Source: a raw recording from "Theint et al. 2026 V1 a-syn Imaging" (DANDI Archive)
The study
Lewy body dementias involve alpha-synuclein aggregates in cortical neurons and impaired visual perception. Thy1-jRGECO1a mice were injected in primary visual cortex (V1) with alpha-synuclein pre-formed fibrils, which seed aggregates, or a control solution, then imaged awake through a cranial window over the following months.

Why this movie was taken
It is one of many recordings of spontaneous or grating-evoked activity, not chosen for what it shows. This awake, head-fixed mouse faced a black screen, without visual stimulus, 2 months after injection; the file does not say which injection. The field is in upper layers of V1. The red calcium indicator jRGECO1a brightens in neurons and their processes when they fire; it does not report aggregates. Left: fluorescence, fixed contrast. Right: same field, dF/F above each pixel's 30th percentile, 0% (black) to +97% (white), smoothed; faint flickering grain is photon noise. Pixels 1.1 µm, each panel about 410 µm wide. Excerpt of 59.6 s from a 3000-frame, 10 Hz recording; 4 raw frames averaged per frame (0.4 s), so faster events are blurred. Sideways motion was aligned; motion in depth and bleaching were not corrected.

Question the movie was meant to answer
Which neurons are active without visual stimulation, when, and how often, for comparison between injection groups and over months?

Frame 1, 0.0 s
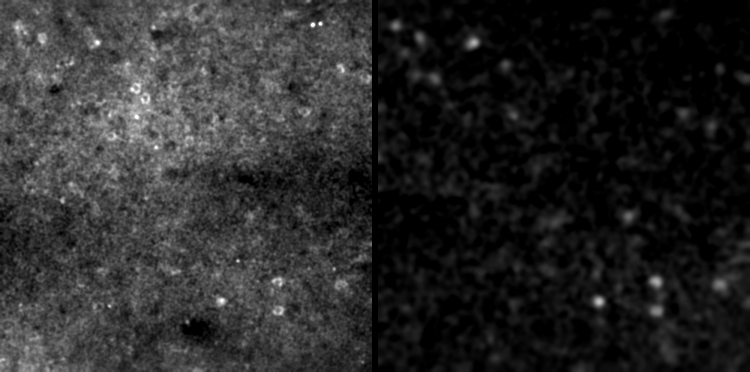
This is a thin optical slice through upper-layer V1, where Thy1-driven jRGECO1a labels mainly excitatory pyramidal neurons. Several cell bodies appear as rings because the indicator fills the cytoplasm and is largely kept out of the nucleus. The haze between them is neuropil, the dense mesh of dendrites and axons, while the dark oval and broad dark band are probably blood vessels or their shadows. When a neuron spikes, voltage-gated channels admit calcium and the indicator brightens within tens of milliseconds. In V1 of Thy1-jRGECO1a lines the signal halves in roughly 0.1-0.2 s after the last spikes (PMC6181368, anaesthetised mice), so a short burst should fill only one or two of these 0.4 s frames, and a signal lasting longer suggests that spiking continues.

With only a black screen to view, firing should reflect recurrent cortical input and the animal's arousal or movement. The recording asks which cells fire, when and how often, as a baseline for testing whether seeded alpha-synuclein alters circuit activity; this animal's injection is unknown.

At this moment activity is sparse. Roughly a dozen soma-sized spots stand modestly above baseline, including a small group in the lower part of the field, while neuropil shows no coordinated rise. A neighbouring pair of clear rings is nearly dark in dF/F, so resting brightness does not mean firing. One frame cannot show whether the raised cells are rising or decaying.

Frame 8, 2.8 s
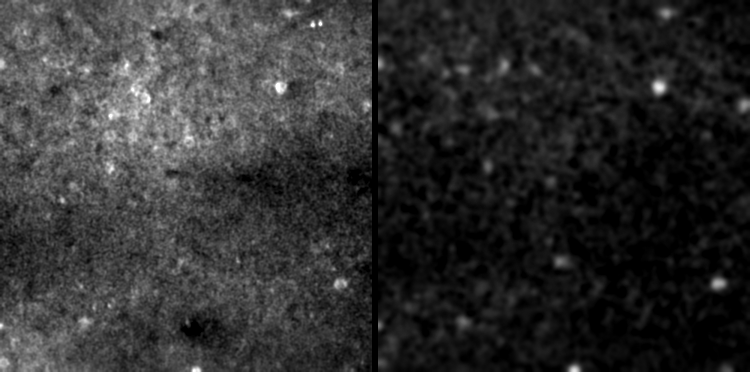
Firing passes quickly from one small set of pyramidal neurons to another, with no sign of the whole population firing together. The lower group from the opening was mostly decaying: one cell is gone by 0.4 s and the others fade by about 0.8 s, fitting brief spiking followed by calcium extrusion and buffering. An upper-left neuron surges at 0.8 s and tapers until 1.6 s, longer than clearance alone would take, so its spiking probably continued. Two cells near the middle of the field light up at 1.6 s and are dim again by 2.0 s, when a left-edge cell and a lower-right one flash instead. Another, left of centre, rises at 2.0 s, peaks at 2.4 s and is nearly back to baseline now.

The brightest somata now, in the upper right and at the bottom edge, were only faint 0.4 s ago, so their calcium is still rising or near its peak. One neuron of the opening group, near the right edge, is raised again after roughly two quiet seconds, so single cells probably repeat. Without a visual stimulus, this scattered turnover probably reflects shifting recurrent input. The slight haze in the upper neuropil could be weak shared input or depth motion, and resting rings have changed since 2.0 s.

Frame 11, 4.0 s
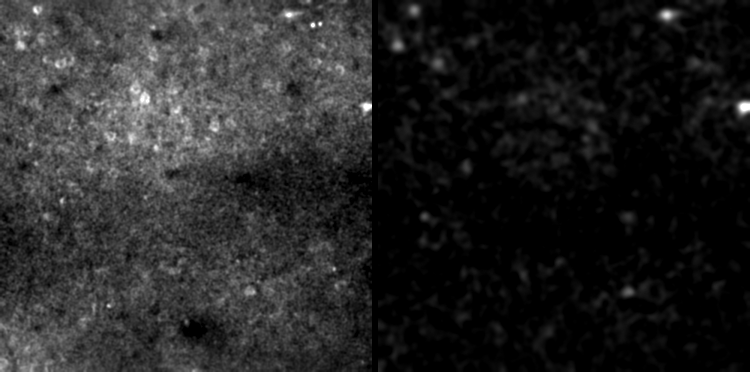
Firing keeps passing between scattered neurons, but several of the longest signals arrive together with a new focal plane. The upper-right soma had peaked at 2.8 s; it dims by 3.2 s and is near baseline by 3.6 s, fitting a brief burst. A neuron near the middle of the upper field is weak at 3.2 s, bright at 3.6 s and almost gone now.

An elongated source at the top edge climbs from 2.8 s and stays high, alongside cells at the right and bottom edges. Resting rings changed between 2.0 and 3.2 s, so a depth shift may have brought these cells into view, and their length of firing cannot be read from brightness alone. Within that plane they still differ: the bottom-edge cell is bright at 3.2 s and drops sharply by 3.6 s, while the right-edge cell is moderate from 2.8 to 3.6 s and becomes the strongest signal now. Those separate time courses suggest spiking on top of any change of focus, with a larger burst at the right edge. Two upper-left neurons also brighten.

Neuropil falls across much of the field at 4.0 s, from about 7% to 1% above baseline, without a comparable change in the resting rings, so waning shared input is a reasonable reading.

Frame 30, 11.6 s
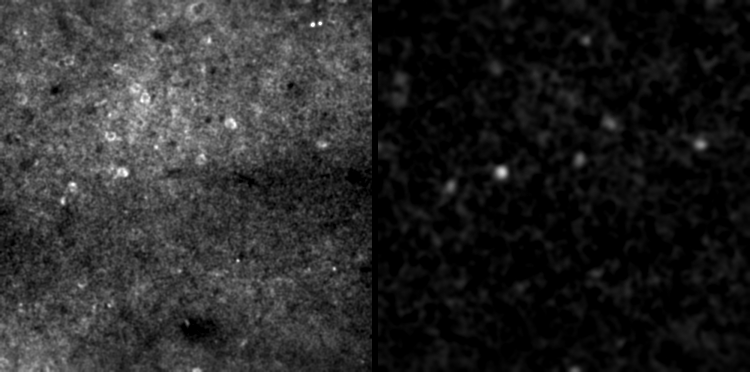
Firing continues to rotate through small, mostly changing sets of neurons, and no population-wide burst appears. By 5.2 s the right-edge and top-edge cells are dark, while three upper-right neurons and a few near the bottom edge are raised. Around 6.0 s the whole field dims for less than a second, with neuropil about 10% below its baseline; a lull in shared input could do this, though an optical cause is possible. Against that dip the ring pair that was silent at the start fires in sequence. The upper partner lights at 6.0 s and peaks at 6.4 s as the lower one joins; the upper is back at baseline by 6.8 s, whereas the lower stays raised until about 8.0 s. Both neurons can fire, and shared input could explain the overlap, but one sequence cannot show it.

Strong bursts follow at 8.8 s in a lower-field neuron and in one just above the dark band on the right. The right-edge and top-edge sources flash together at 9.6 s while resting rings change, so refocusing may have returned them. Now the strongest response comes from a neuron left of centre. A weaker cell beside it is modestly raised at 9.2, 10.4 and 11.6 s, fitting repeated low-rate spiking rather than one decaying transient.

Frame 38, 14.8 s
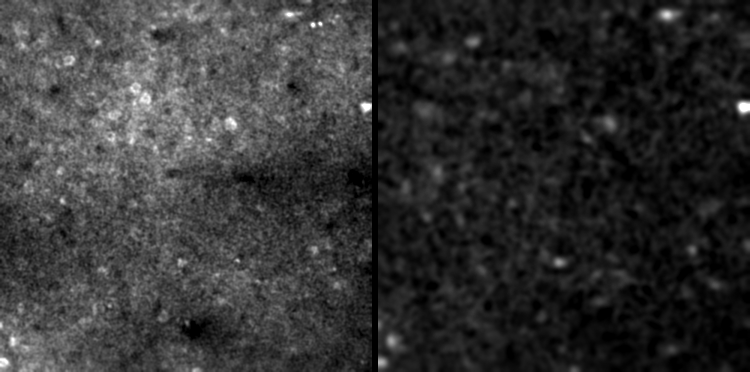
The network keeps handing activity between individual pyramidal neurons, but now with sharper bursts and a partial return of neuropil signal. The strong cell left of centre is almost silent by 12.0 s, so its event was brief. An upper-left neuron is weak at 12.8 s, peaks at 13.2 s and declines slowly to 14.8 s, suggesting tapering spiking rather than clearance alone. Near the pair of rings, another neuron leaps from baseline to very bright between 13.2 and 13.6 s, is weak by 14.4 s and nearly gone now, fitting a strong, compact burst. A lower-field cell stays modestly raised from 13.6 s onward, probably through sustained low-rate firing.

The top-edge source flashes at 13.2 s, drops to baseline and brightens again now. Its first flash comes while the resting rings change, so it may be a passing shift in depth as easily as a burst. The right-edge cell is firmer: it stays at baseline through the 13.2 s flash and rises steeply only now, with the rings steady, which fits spiking.

Neuropil signal is low from 12.8 to 13.6 s, then rises diffusely to about 10% above baseline at 14.8 s without most somata joining. The rings hold during this rise, so shared input or a change in arousal is more likely than a large depth shift. In layer 2/3 of V1, neuropil is far more coherent across the surface than cell firing (PMC5519560).

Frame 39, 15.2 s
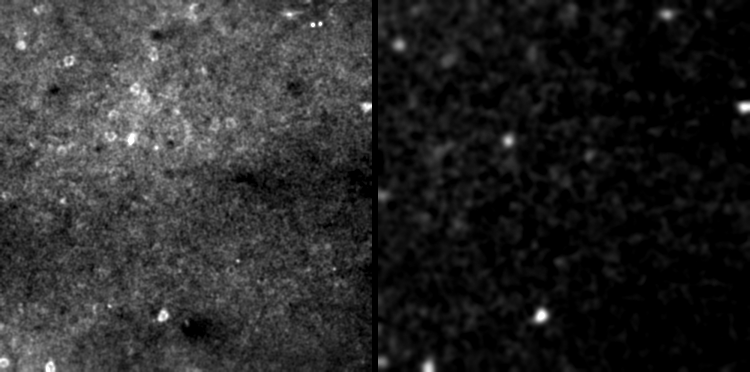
A new handful of neurons fires within 0.4 s as the neuropil signal falls back. The clearest rises are in a soma beside the dark oval in the lower field, one left of centre just below the pair of rings, one at the bottom edge and a weaker one at upper left. The first two were near baseline at 14.8 s, and their size suggests bursts, which would need to persist or decay smoothly to be convincing.

Meanwhile the lower-field cell that had stayed raised since 13.6 s drops almost to baseline, and neuropil falls across the field from about 10% to 3%. A few rings look crisper, but the resting pattern as a whole changes no more than between most neighbouring frames, so a large depth shift is unlikely and a small one remains possible. A brief pulse of shared input or arousal that is already fading would fit both the neuropil rise and this fall. With most of that light gone, rings also stand out better against their surroundings, without any movement. The right-edge cell remains bright, consistent with its ongoing burst, while the top-edge source declines.

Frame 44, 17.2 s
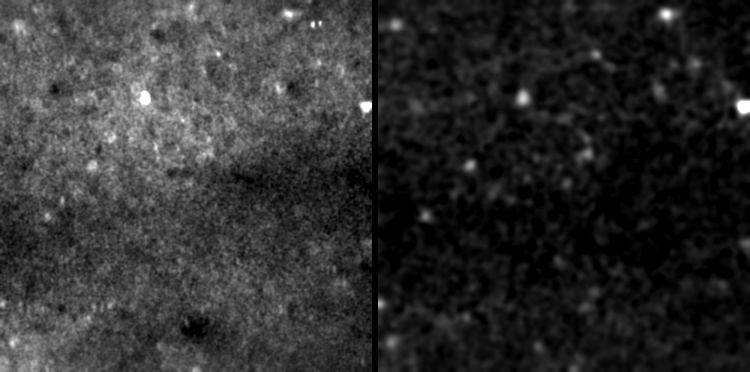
The network briefly recruits a local group, then returns to scattered firing. At 15.6 s about five neighbouring neurons left of centre are raised together, including the one that brightened at 15.2 s, and a few lower-field cells join weakly. The resting rings hold at their onset, so shared local input is the better explanation for the joint rise. Most have dimmed by 16.0 s, but rings do change then, so their loss is harder to read.

Two later events are firm evidence of spiking. A neuron near the middle climbs from 15.6 s, peaks at 16.4 s and tapers through 17.2 s, while an upper-right neuron jumps up at 16.4 s and decays over the next 0.8 s. The soma beside the dark oval fades over two frames, fitting a brief burst.

The right-edge cell sinks to about a third of the display scale by 16.4 s, then surges again, and the top-edge source falls and returns in step. At 17.2 s the lower partner of the ring pair also flares while its neighbour stays dark. That frame looks unlike those around it: rings blur and neuropil rises, so focus has probably shifted and may contribute to all three returns.

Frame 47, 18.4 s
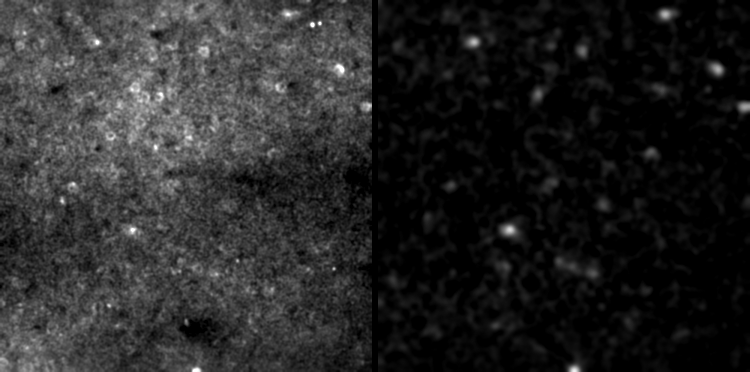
The tissue settles into a sharper plane and firing shifts to a new scattered set of neurons. Between 17.2 and 17.6 s neuropil signal drops, resting rings become crisp, and the flare in the lower partner of the ring pair vanishes together with several weaker spots. One focus change could explain all of this, so that neuron's loss should not be read as calcium clearance. The right-edge cell stays bright through the shift and dims between 18.0 and 18.4 s without falling to baseline, so it is probably still spiking at a lower rate. The top-edge source remains raised as well, though it lies in view only while this plane lasts.

Several neurons left of centre rise weakly at 18.0 s with a slight neuropil return, then mostly fade, so their coincidence is weak evidence for shared input. More convincing are an upper-right neuron raised at both 18.0 and 18.4 s, and three cells (upper left, left of centre below the dark band, and at the bottom edge) that go from weak to bright while neuropil falls and the rings hold steady, which fits new bursts.

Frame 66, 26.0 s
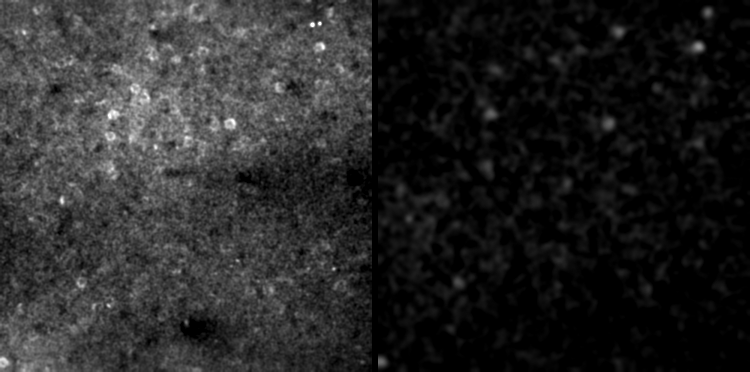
Firing thins by 21.6-22.8 s, then strengthens at 23.6 s in about fifteen neurons, still a small minority, before ebbing again. The right-edge neuron is raised until 19.6 s, dips, is bright again at 20.4 and 20.8 s and dark by 21.2 s. The top-edge source, the upper-left neurons and a left-edge cell come and go with it: they brighten by 20.8 s, when neuropil rises and the resting rings change, and most drop within 0.4 s. A shared depth shift explains so many joint changes more simply than shared spiking, though movement of the animal could cause both.

The rise around 23.6 s is better evidence of firing, because the rings are unusually steady. Two neurons along the top edge begin at 23.2 s, reach the top of the dF/F scale at 23.6 and 24.0 s and are gone by 24.8 s, which fits bursts lasting about a second. Upper-right cells join at 23.6 and 24.0 s, and a neuron left of centre peaks at 24.4 s. This staggered recruitment is compatible with shared drive.

One upper-right soma is bright at 23.6 s, absent at 24.8 s and raised now. Its resting ring disappears and returns too, so depth motion may contribute. Another neuron near the middle is modestly active now.

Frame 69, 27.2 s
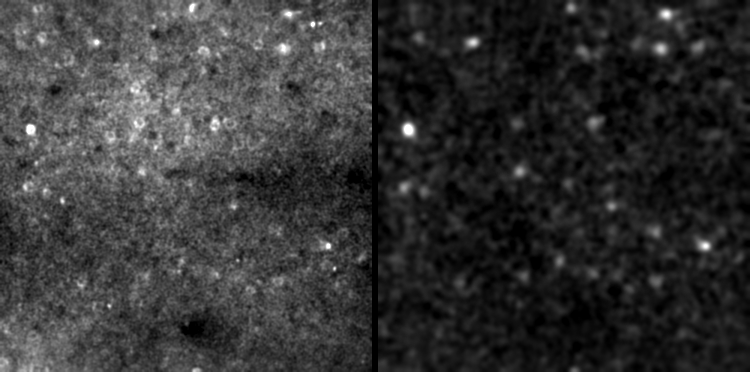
After a quiet stretch around 26.4 s, several widely separated neurons build up together, one of the strongest joint rises so far: about sixteen somata, still a small minority of the field. The left-edge neuron gives the clearest burst: it is at baseline at 26.4 s, moderate at 26.8 s and at the top of the dF/F scale now, so calcium is probably summing over successive spikes. A neuron low near the right edge jumps up only now, so recruitment is staggered. Neuropil rises with them to about 10% above baseline across the whole field, which fits shared input or a change in arousal.

The upper-left neuron and the top-edge source climb over the same frames, but these two also came up together at 20.8 s with a change of rings. Different resting rings appear and the dark oval blurs here too, so the plane has probably moved back to where they are visible, and their part in the joint rise is uncertain, as are the fainter new spots. The upper-right soma vanishes with its ring at 26.4 s and returns with it at 26.8 s, which strengthens the depth-motion explanation for its flickering at 24.8 to 26.0 s.

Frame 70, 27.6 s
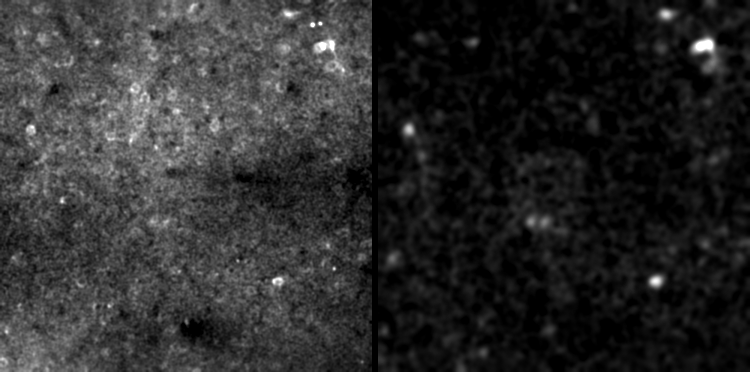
The joint rise at 27.2 s does not grow into a population event; firing passes to a few other neurons. The strongest is a compact source at upper right, apparently two touching somata. It was only modestly raised at 27.2 s and is now at the top of the dF/F scale, suggesting a strong burst. A thin process running down from it is also bright, probably a dendrite admitting calcium as spikes back-propagate. If these are two cells, shared input could explain their firing together, but light spilling from one to the other is possible.

A lower-right neuron also climbs from faint to bright, and two adjacent neurons near the middle rise modestly. The left-edge cell dims but stays raised, as expected when a burst ends.

Neuropil falls and the dark oval sharpens, so focus has shifted again. The near-loss of the upper-left neuron and the disappearance of the one low near the right edge therefore cannot be read as calcium clearance alone.

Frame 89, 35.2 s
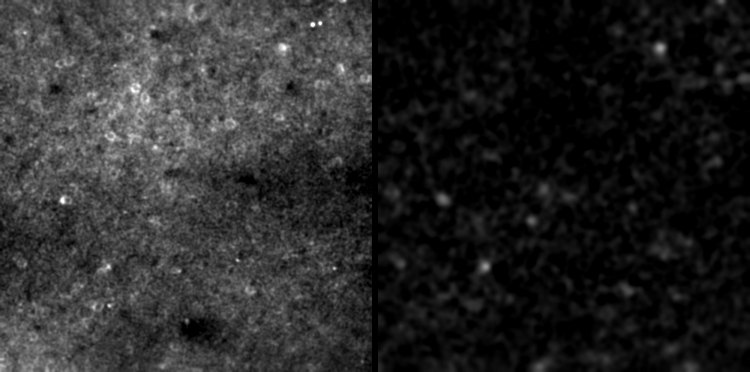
Firing stays sparse and keeps moving between neurons, with a near-silent spell around 30.4 to 30.8 s when at most one soma stands out. The bright upper-right double source stays at the top of the dF/F scale until 28.4 s, shrinks to one still strong spot by 28.8 s and is near baseline at 29.2 s. Its process has darkened by 28.8 s. Calcium held up for over a second fits continued spiking, then clearance.

Two neurons right of the middle are raised at 28.8 s, two sources at the right edge at 30.0 s, and a few lower-field cells at 31.2 s. Longer bursts then come in succession. A lower-left neuron stays bright from 32.0 to 33.2 s, with a faint extension that may be a dendrite. As it fades, another neuron near the middle flashes at 33.2 s, and one beside the pair of rings stays bright from 33.6 to 34.4 s. This last burst is especially convincing because its resting ring is visible before and after at baseline dF/F, so depth motion alone cannot explain it. Signals lasting about a second require repeated spiking rather than one slow decay.

All are over now, leaving only weak, scattered signals. One lies close to the lower-left burst but slightly displaced, so it could be a neighbour.

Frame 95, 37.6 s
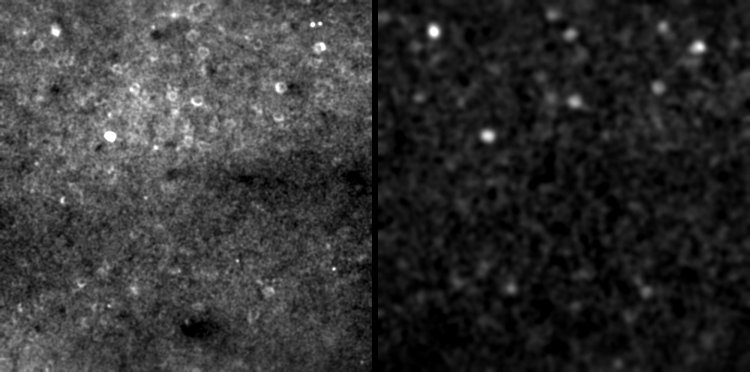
Firing is sparse until 36.8 s, then several neurons in the upper half of the field rise together, still a small minority of the population. The clearest spiking is in a neuron left of centre. It jumps from baseline to very bright at 36.0 s, falls to a weak signal by 36.8 s, edges up at 37.2 s and surges again now. Its resting ring stays visible between the two flashes, so depth motion alone cannot explain them; two bursts with partial calcium clearance between them fit better.

An upper-left neuron, one near the upper right edge and one above the middle brighten only in the last 0.4 s, while another upper-right neuron was already raised at 37.2 s. Neuropil rises with them, from about 1% below to 9% above baseline within 0.8 s. The resting pattern changes little between 36.8 and 37.6 s, so shared input or an arousal change is more likely than refocusing to have linked these cells, making this one of the cleaner joint rises. A small depth shift could still explain the loss of two lower-field cells raised at 37.2 s. A brief right-side flash at 35.6 s disappears along with its ring and is uncertain.

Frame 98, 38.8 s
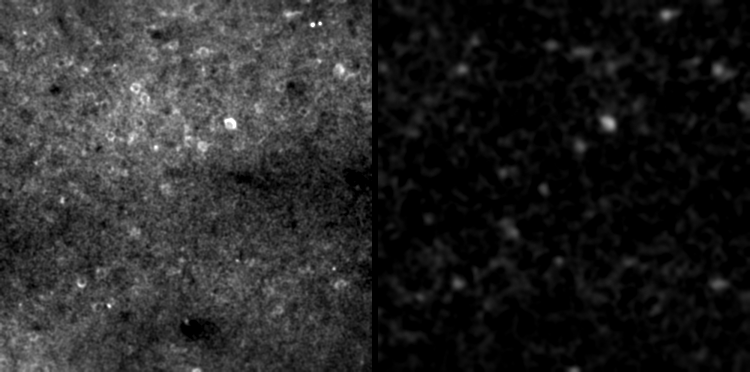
The upper-field rise breaks up within about 0.4 s, and firing is handed to other neurons rather than growing into a population event. The neuron left of centre dims by half a second after its second burst and reaches baseline by 38.4 s. Its resting ring remains faintly visible, so calcium clearance fits better than loss of focus. The upper-left neuron falls in steps too, to about half at 38.0 s and lower at 38.4 s, fitting the end of a burst rather than an abrupt loss.

Two lower-right neurons flare at 38.0 s, one from a weak start, then taper over the next 0.8 s. An upper-field neuron is raised at 38.0 and 38.4 s and nearly dark now with its ring still visible, again fitting a short burst. The top-edge source and the right-edge cell peak together at 38.4 s and are already dimming. As before they appear just when the resting rings change, so a brief depth shift may have carried both into view. The strongest signal now is a neuron right of the middle, faint at 38.4 s, so its calcium is still rising or near its peak.

Neuropil signal falls steadily meanwhile, from about 9% to 2% above baseline, which could mean waning shared input.

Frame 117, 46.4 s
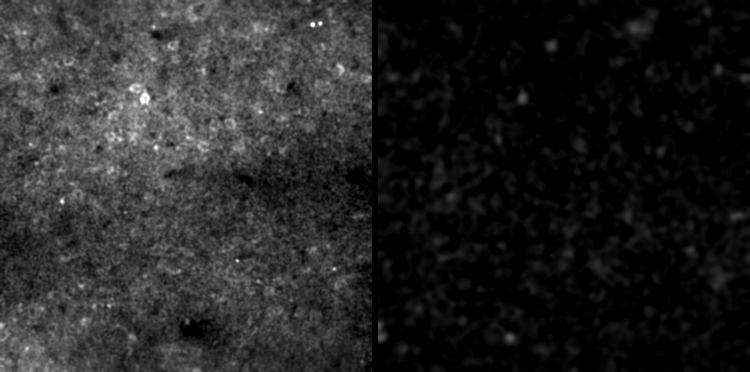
Firing keeps moving between small sets of neurons, then thins to one of the quieter moments so far. The neuron right of the middle weakens at 39.2 s, rises to a second, larger peak at 40.0 s and is weak by 40.4 s, fitting two bursts. A lower-left neuron fires strongly at 39.2 and 39.6 s, joined at 39.6 s by one below the dark band. About six upper-field neurons are raised at 41.2 s, and most have changed by 42.4 s.

An upper-field neuron gives the clearest repeat: modest at 41.2 s, at the top of the dF/F scale at 42.8 s, low by 43.6 s and at the top again at 44.0 s, while its surroundings keep the same rings. Two bursts just over a second apart fit well. A lower-right neuron flashes at 44.0 s too, and one beside the dark oval is raised at 42.8 and 43.2 s. An upper-left neuron flashes at 45.2 s; its ring was visible at 42.4 s near baseline, which favours spiking.

By contrast, one upper-right and one lower-left neuron are raised at 42.4 and 45.2 s but vanish with their rings at 44.0 s, so depth motion could link them. Now the lower partner of the ring pair is modestly active, while neuropil signal is low.

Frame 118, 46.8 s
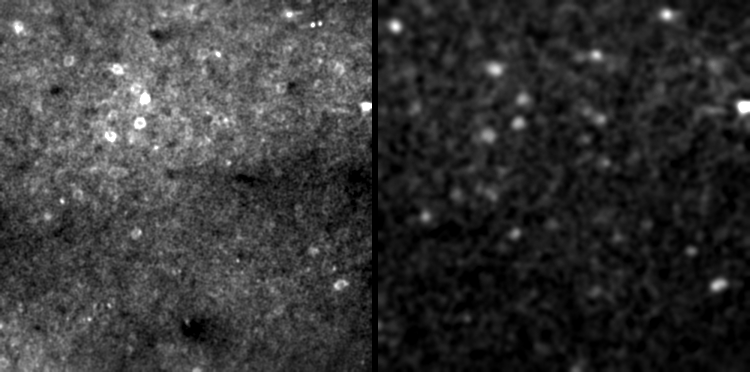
Many scattered neurons brighten together within 0.4 s, the broadest joint rise described so far: about nineteen somata, though most of the field still shows no response. The strongest is the right-edge source, which goes from near baseline to the top of the dF/F scale, and a thin process beside it may be a dendrite sharing the calcium rise. The top-edge source, two upper-left neurons and a lower-right one also jump. Near the ring pair, two cells just below it and its lower partner rise, while the upper partner stays dark.

Neuropil signal lifts across nearly the whole field, to about 11% above baseline, so shared recurrent input or an arousal change could be recruiting these cells. The plane clearly jumps as well: the resting rings change as sharply here as anywhere so far, and the top-edge and right-edge sources have repeatedly appeared together at such changes. Depth motion therefore probably accounts for part of the somatic rise. If the animal moved, one event could both shift the brain and drive the cortex; axial shifts of several microns occur in awake V1 imaging (PMC7318612). One neuron left of centre already had a visible ring near baseline dF/F, which makes spiking more likely there.

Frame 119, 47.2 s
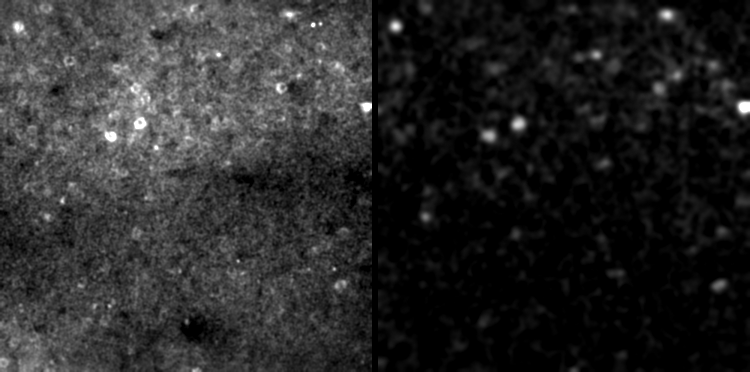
The joint rise narrows to a smaller set of neurons within 0.4 s, so it does not grow into a population event. The resting rings hold between these two frames, so fading activity rather than a new change of focus explains most of what is lost. Neuropil drops from about 11% to 2% above baseline in the same step, as a short pulse of shared input would.

The right-edge source stays at the top of the dF/F scale, and the upper-left corner and top-edge neurons also remain bright, fitting continued or very recent firing in the plane that has just come into view. Two neurons just below the ring pair hold their signal, and one brightens further while neuropil falls, so both are probably spiking. They are separate from the pair itself: its lower partner, raised at 46.8 s, is back to baseline with its ring still visible, and the upper partner never joined.

An upper-left neuron drops steeply and the lower-right neuron dims with its ring visible, both fitting calcium clearance after brief bursts. A crisp ring at upper right shows only a modest rise. The thin process beside the right-edge source fades while that source stays bright, so its proposed dendritic link remains uncertain.

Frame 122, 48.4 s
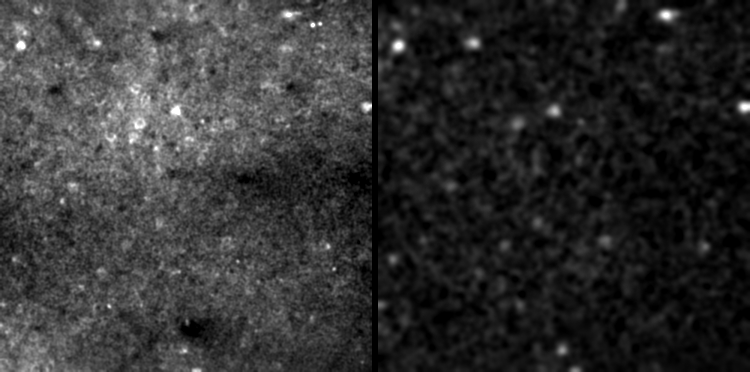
The broad joint rise finishes breaking up, and firing passes to other neurons while a few sources stay active. The two neurons just below the ring pair decay at different times: one weakens by 47.6 s, flickers at 48.0 s and is near baseline now, while the other stays bright through 48.0 s and then dims. Their rings remain visible, so bursts of different length followed by calcium clearance fit better than loss of focus. The right-edge and top-edge sources stay high while the plane holds, probably through continued spiking.

An upper-left neuron climbs from weak at 47.6 s to bright at 48.0 s and is slightly lower now. A neuron beside the ring pair brightens only now; its faint outline was present at 48.0 s near baseline, which favours spiking. The upper-left corner cell fades gradually, and the bright source now lies about 20 µm away, so it is probably a neighbour rather than a second burst.

Neuropil rises diffusely again to about 8% above baseline, while fewer somata are raised than at 48.0 s and the rings change little. Weak shared input that does not drive most of these somata is the likelier reading, though a small focus shift is possible. The abrupt loss of a second top-edge neuron remains uncertain.

